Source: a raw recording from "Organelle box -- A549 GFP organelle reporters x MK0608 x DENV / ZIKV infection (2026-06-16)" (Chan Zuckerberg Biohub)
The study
Live A549 human lung adenocarcinoma cells carrying one GFP organelle marker and one mCherry virus reporter are imaged with or without dengue or Zika virus, and with MK-0608, an inhibitor of viral genome replication, or DMSO vehicle.

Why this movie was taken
It is one of 16 fields of Zika-infected cells given 30 µM MK-0608 with this marker; other wells cover infected DMSO and uninfected cells with either treatment. Top left: GFP-TOMM20 (mitochondrial outer membrane), a maximum projection that may not span the cells' depth. Top right: label-free phase, one plane. Bottom left: mCherry pAL17, a ZIKV translocation sensor; from general knowledge, not the record, such sensors sit in the endoplasmic reticulum and enter the nucleus once cut by the viral protease. Bottom right: merge, GFP green, mCherry magenta. Spinning-disk confocal, 0.353 µm per pixel. Four frames, at 0, 6, 12 and 18 h after the first; filming began a few hours after virus was added, dose not given. Gamma 0.7, fixed contrast; the brightest parts can saturate. No bleaching, drift or focus correction. Cells can move, divide or detach unseen between frames; fields of one well may overlap.

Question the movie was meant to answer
In virus-exposed cells given MK-0608, where is the sensor signal over time, and what do the mitochondria and cells look like?

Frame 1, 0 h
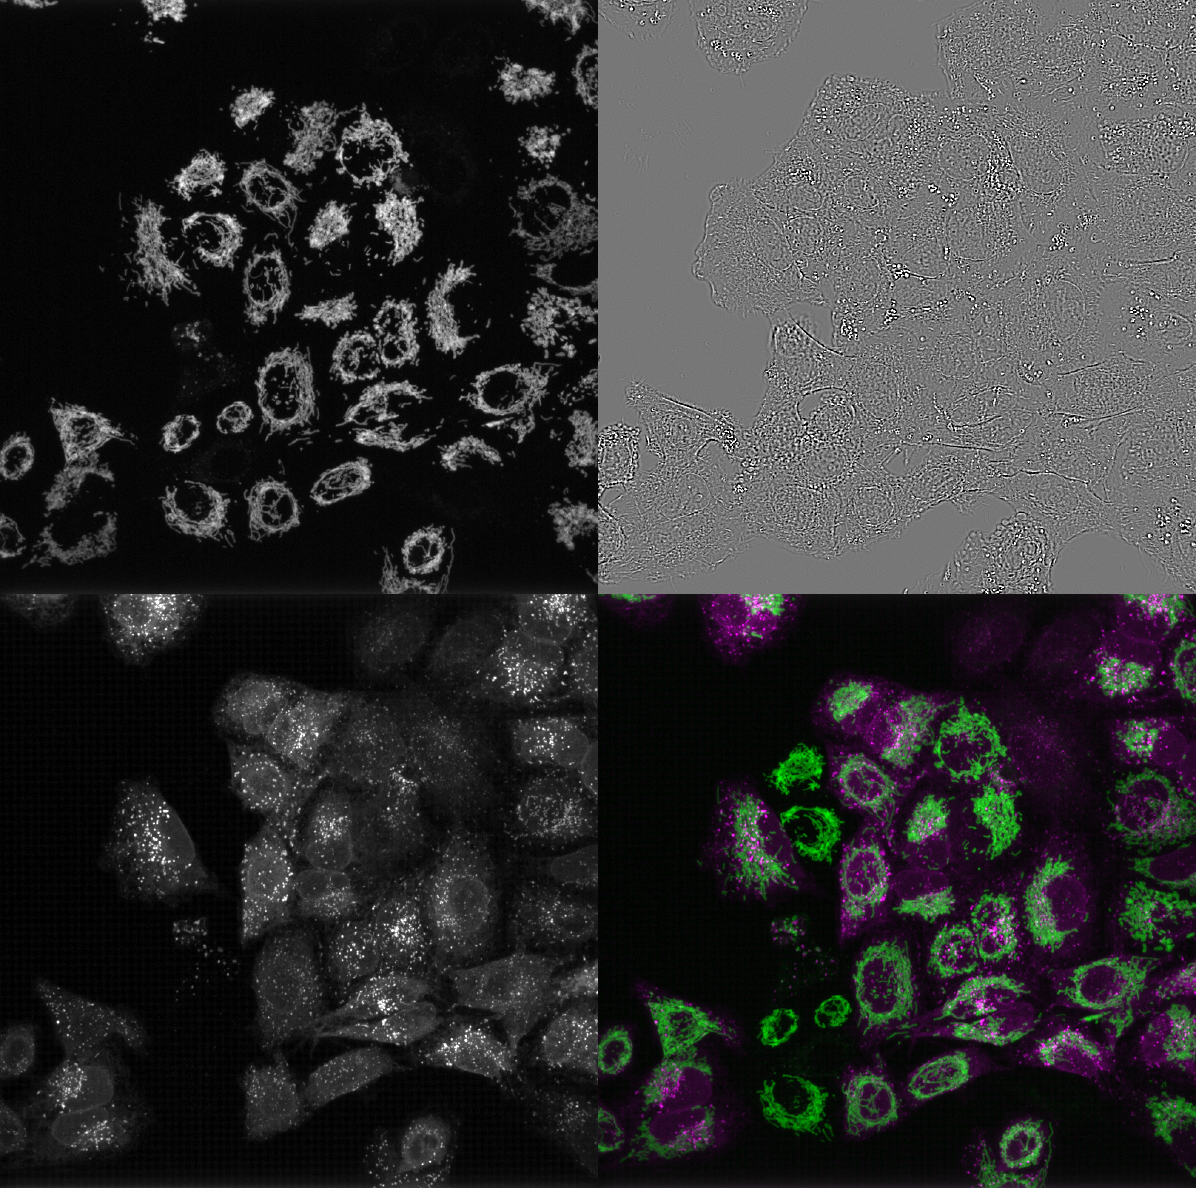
These A549 cells carry two reporters of a contest between Zika virus and a drug. Zika's RNA genome is normally translated at the endoplasmic reticulum into a polyprotein, which the viral NS2B-NS3 protease helps cut, and the viral polymerase then copies the genome, multiplying the protease. In sensors of this kind, that protease frees mCherry to enter the nucleus. MK-0608, a nucleoside analogue, blocks copying rather than cleavage, so little protease should accumulate beyond what incoming genomes encode. The test is whether the sensor stays out of nuclei and the cells stay healthy.

A few hours into exposure, the cells form a flat, spread island with a free edge and no widespread rounding. TOMM20 outlines threadlike, often branched mitochondria, ringing the nucleus in some cells and gathered on one side in others; short fragments are few, so nothing suggests general mitochondrial breakdown.

The sensor fills the cytoplasm faintly and rims many nuclei, as expected if it sits in the endoplasmic reticulum, which is continuous with the nuclear envelope. It also concentrates in bright perinuclear puncta, probably lysosomes or aggregates, since mCherry resists degradation. Several nuclei show faint to moderate signal without strong filling. Uninfected cells have the same puncta and weak nuclear signal, so this is probably the sensor's baseline rather than cleavage. Expression is uneven: some cells with bright mitochondria have almost no sensor, and so cannot report infection.

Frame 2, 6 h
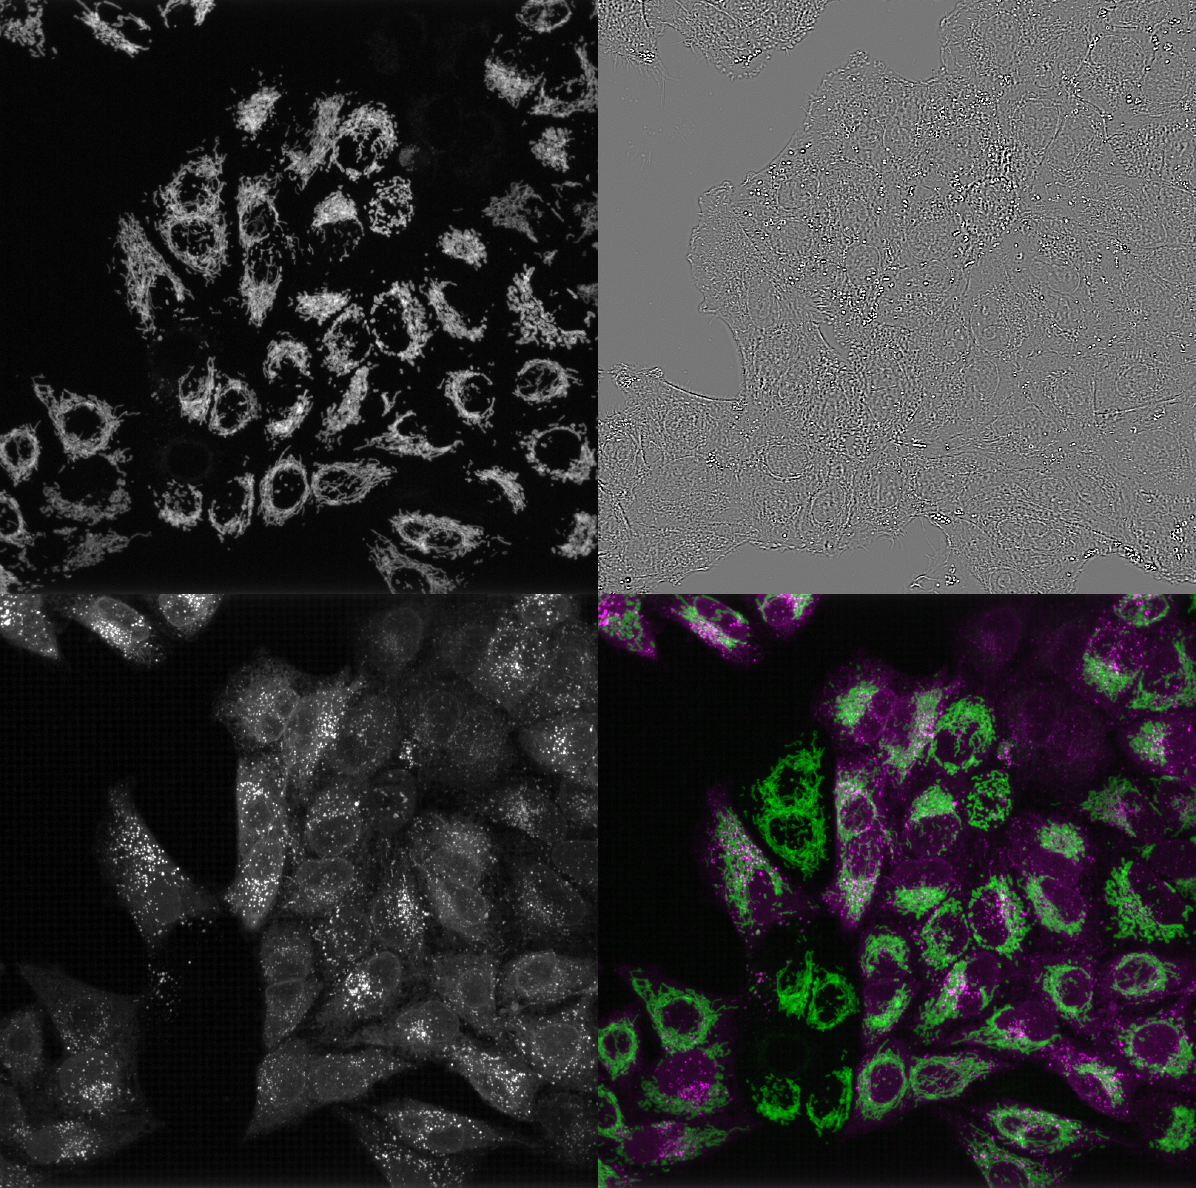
The cells are still behaving like a healthy, growing culture, and Zika protease activity has not become evident. No nucleus has strongly filled with sensor; mCherry remains diffuse in the cytoplasm, around nuclear rims and in perinuclear puncta, with the same weak nuclear signal in some cells. That fits MK-0608 limiting genome copying and so protease supply, but it is no evidence for the drug yet: infected cells given only vehicle also keep nuclei largely unfilled at this time, and uninfected cells look the same.

Division probably continued: a large sensor-positive cell near the island's centre has been replaced by two smaller neighbours with mitochondria capping opposite outer sides, and a single sensor-negative cell near the lower edge by a pair. The small sensor-negative pair nearby has spread, and cells have closed internal gaps in the island.

Mitochondria mostly stay threadlike. One cell in the upper part of the island now holds short, scattered pieces. It has also rounded up, with a high-contrast circular outline in phase and sensor confined to a compact disc, so it is probably entering or passing through mitosis, when mitochondria normally fragment, rather than suffering damage.

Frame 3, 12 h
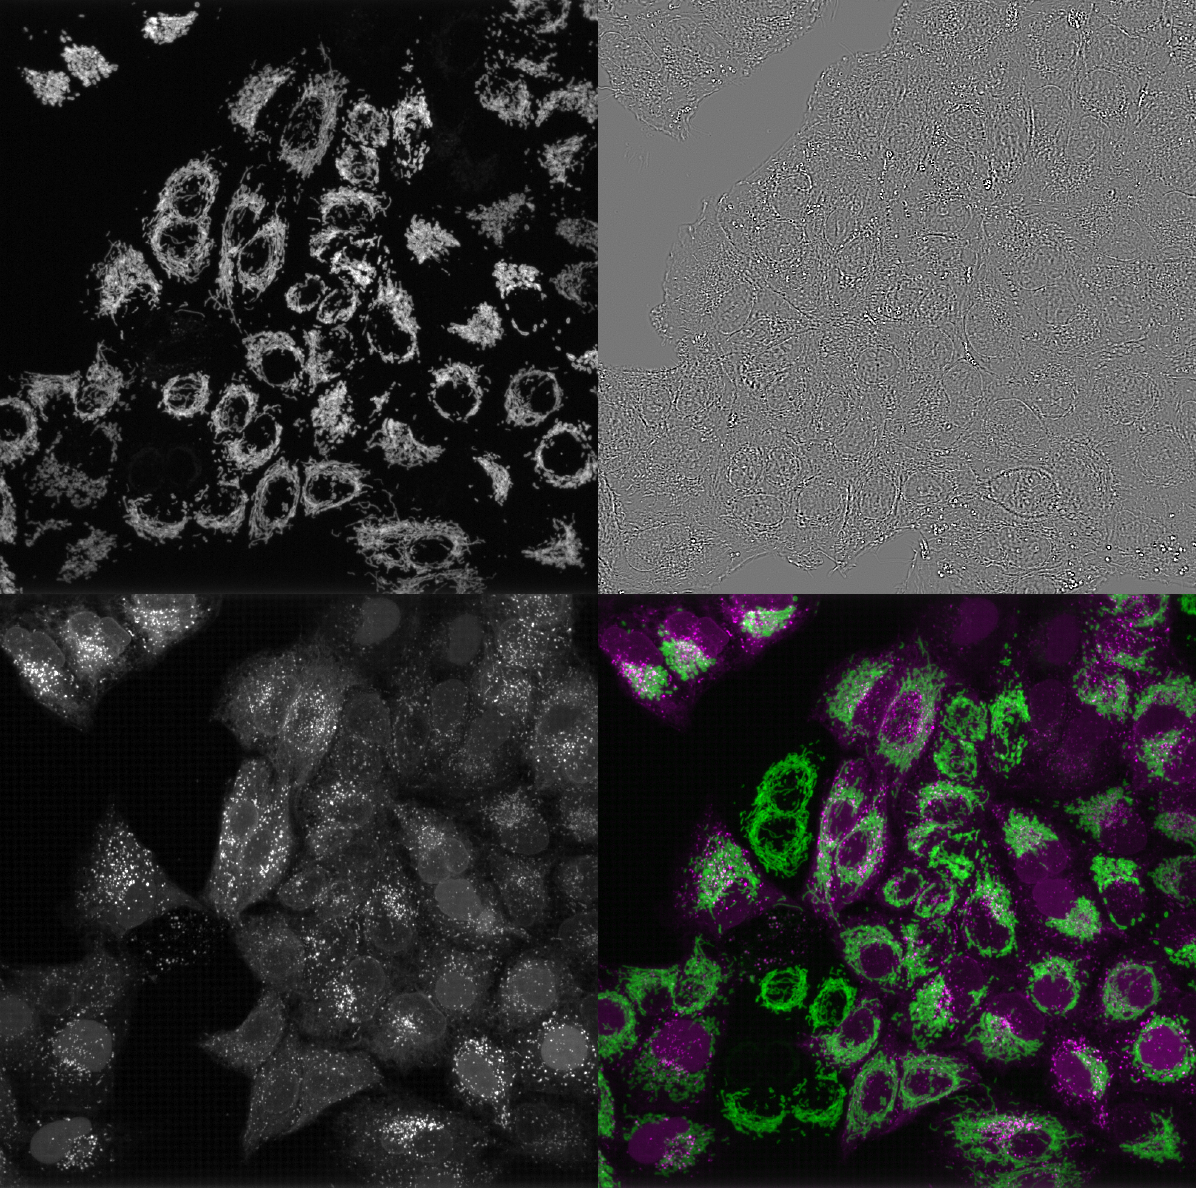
Zika protease activity has probably now reached detectable levels in some cells despite MK-0608. Since 6 h, sensor has filled several nuclei more brightly than their surrounding diffuse cytoplasm, clearest in the cells at the lower left, a cluster at the lower right and one of a pair right of centre. In the lower-left cells nuclear signal has risen by about two thirds. Two cells along the upper edge have dimmer nuclei, but these cells carry little sensor, and their nuclei are still more than twice as bright as their cytoplasm. Many neighbours have no such filling, and sensor-negative cells cannot report.

Virus-independent leakage is unlikely to explain this, because uninfected fields, with or without drug, show no comparable filling. An infected field given only vehicle has many more filled nuclei by now, roughly three times as many, so the drug has probably slowed the process, though this compares few fields and unmatched cell numbers. The patchiness fits cells receiving different amounts of virus, or the drug limiting copying unevenly. Cleavage is irreversible, so freed mCherry can also build up from modest protease made on incoming genomes; the frames cannot separate that from residual replication.

Cells with filled nuclei remain spread and mostly keep threadlike or clustered mitochondria, so no general collapse accompanies the signal. Division probably continues: one faint TOMM20 outline near the lower edge has become two. The cell that had scattered mitochondria cannot be followed confidently.

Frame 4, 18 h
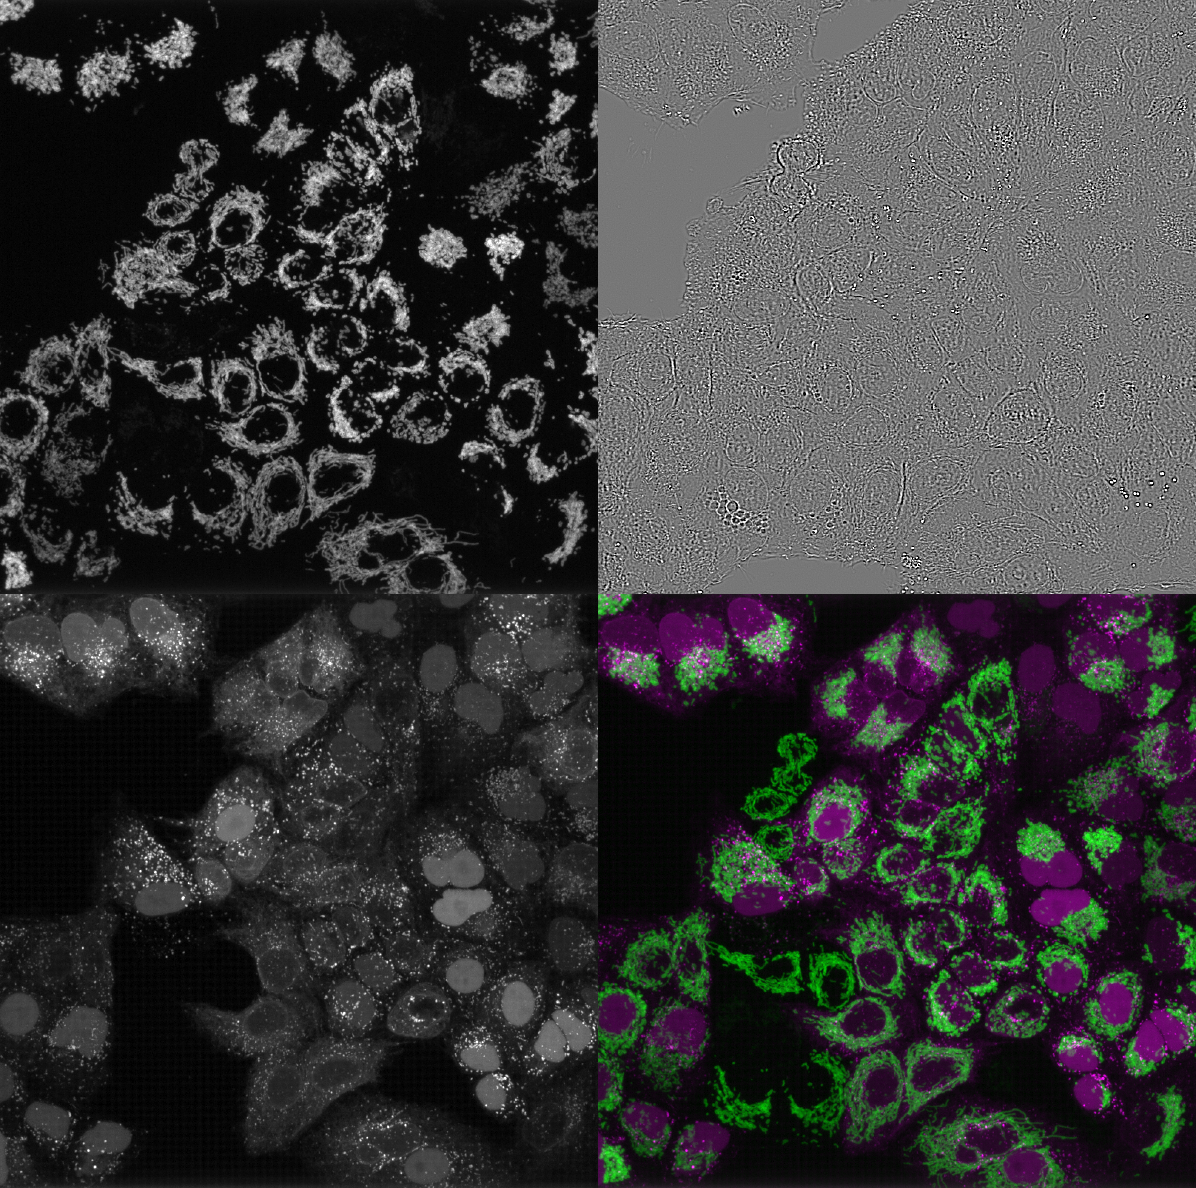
Zika protease activity has probably spread to many more cells, so MK-0608 has not kept the sensor out of nuclei in this field. The change is probably virus-dependent: nuclei in uninfected cells given the same drug stay unfilled, while an infected field given only vehicle shows more filled nuclei still. Here two of the three cells at the upper left, several right of centre and at the upper right, and the lower-right cluster have nuclei brighter than their surrounding cytoplasm. The triangular cell at the island's left edge, flat since 0 h, has about doubled its nuclear signal since 12 h. Beside it, one nucleus is among the brightest in the field while its close neighbour remains unfilled. Diffuse cytoplasmic sensor has faded around many filled nuclei, as expected if it moved rather than being newly made. The lower-central pair still keeps its nuclei darker than its cytoplasm.

Some filled nuclei are indented or lobed, with mitochondria packed beside them. In A549 cells, Zika's replication vesicles can cluster on one side of the nucleus [PMC13288479] and might press on it, but abnormal division is an alternative. Mitochondria are shorter and more scattered in several central cells, but uninfected drug-treated cells show a similar mixture now, so this need not be infection. One such cell is rounded, with a dark central band in its sensor, and is probably in mitosis.

A sensor-negative cell has developed a cluster of vacuoles up to about 4 µm across, of unknown cause. At the upper-left edge, two sensor-negative cells have been replaced by about four smaller ones, two still rounded and touching, so division explains them better than detachment. Most cells remain spread.

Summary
Zika translates its genome at the endoplasmic reticulum, and the viral protease made there should free the sensor's mCherry to enter nuclei. MK-0608 blocks genome copying rather than cleavage, so it should limit protease supply without stopping protease already made. At 0 and 6 h the A549 cells kept the sensor mainly in diffuse cytoplasm, nuclear rims and perinuclear puncta, with weak signal in some nuclei, as uninfected cells do. They stayed spread, closed gaps and probably divided. By 12 h about ten nuclei had filled, notably at the lower left and lower right, and by 18 h at least two dozen had, including two upper-left cells and a group right of centre, while diffuse cytoplasmic signal faded around many of them. This probably reports accumulating protease activity, but filling remained patchy: the lower-central pair stayed unfilled. Mitochondria kept threads in many cells and became shorter or scattered in some, as also happens in uninfected cells. Most cells remained spread through 18 h and division probably continued: two sensor-negative cells at the upper-left edge were replaced by about four small ones. One cell became strongly vacuolated.

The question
The movie answers the descriptive question clearly for sensor-expressing cells: signal is mainly cytoplasmic and punctate at 0 and 6 h, nuclear in a minority at 12 h and in many at 18 h, while puncta persist. Mitochondria range from long threads to short fragments or compact one-sided clusters, without general collapse, and most cells look attached and spread. The comparison fields sharpen the reading. Uninfected cells, with drug or vehicle, keep nuclei unfilled through 18 h, so the filling is probably virus-dependent. An infected vehicle field already had about 35 filled nuclei at 12 h and 44 at 18 h, against about 10 and 24 here; a second field of this well gave about 11 and 33. That fits a delay or partial inhibition rather than a block, although in Vero cells a lower dose, 11 µM, almost abolished viral antigen [PMC4862633]. Counts are approximate, cell numbers are unmatched, and only one infected vehicle field was compared, so the size of the effect is not settled. Residual replication and cleavage by protease from incoming genomes both remain possible. Cells lacking sensor cannot report, and four frames cannot time entry into each nucleus.

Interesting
1. Filled nuclei often lie beside other filled nuclei, as in the group right of centre at 18 h, yet at the island's left edge one of the brightest nuclei touches an unfilled, sensor-positive neighbour. Sisters may share an inherited infection, or virus may enter unevenly. Confidence is low, since crowding alone groups cells. Frequent imaging with lineage tracking, then staining for viral RNA, would test this.

2. Some filled nuclei are indented or lobed beside compact mitochondria at 18 h, and many filled nuclei in the infected vehicle field are too. Zika replication vesicles cluster on one side of the nucleus in A549 cells [PMC13288479] and could be pressing on it, but one-sided mitochondria were already present at 0 h and in uninfected cells, unfilled nuclei hide their shape, and abnormal division could give lobes. Confidence is moderate for the shapes, low for the cause. Stain for double-stranded RNA, ER and lamin, and compare with drug-treated uninfected cells.

3. A sensor-negative cell at the lower edge holds a cluster of vacuoles up to about 4 µm across at 18 h that was absent at 12 h. Swollen endosomes, ER or lipid droplets could look similar in phase. Coarse vesicles also appear in some uninfected cells, so a single cell says little about cause. Organelle dyes and counts across the four conditions would separate infection from drug stress.

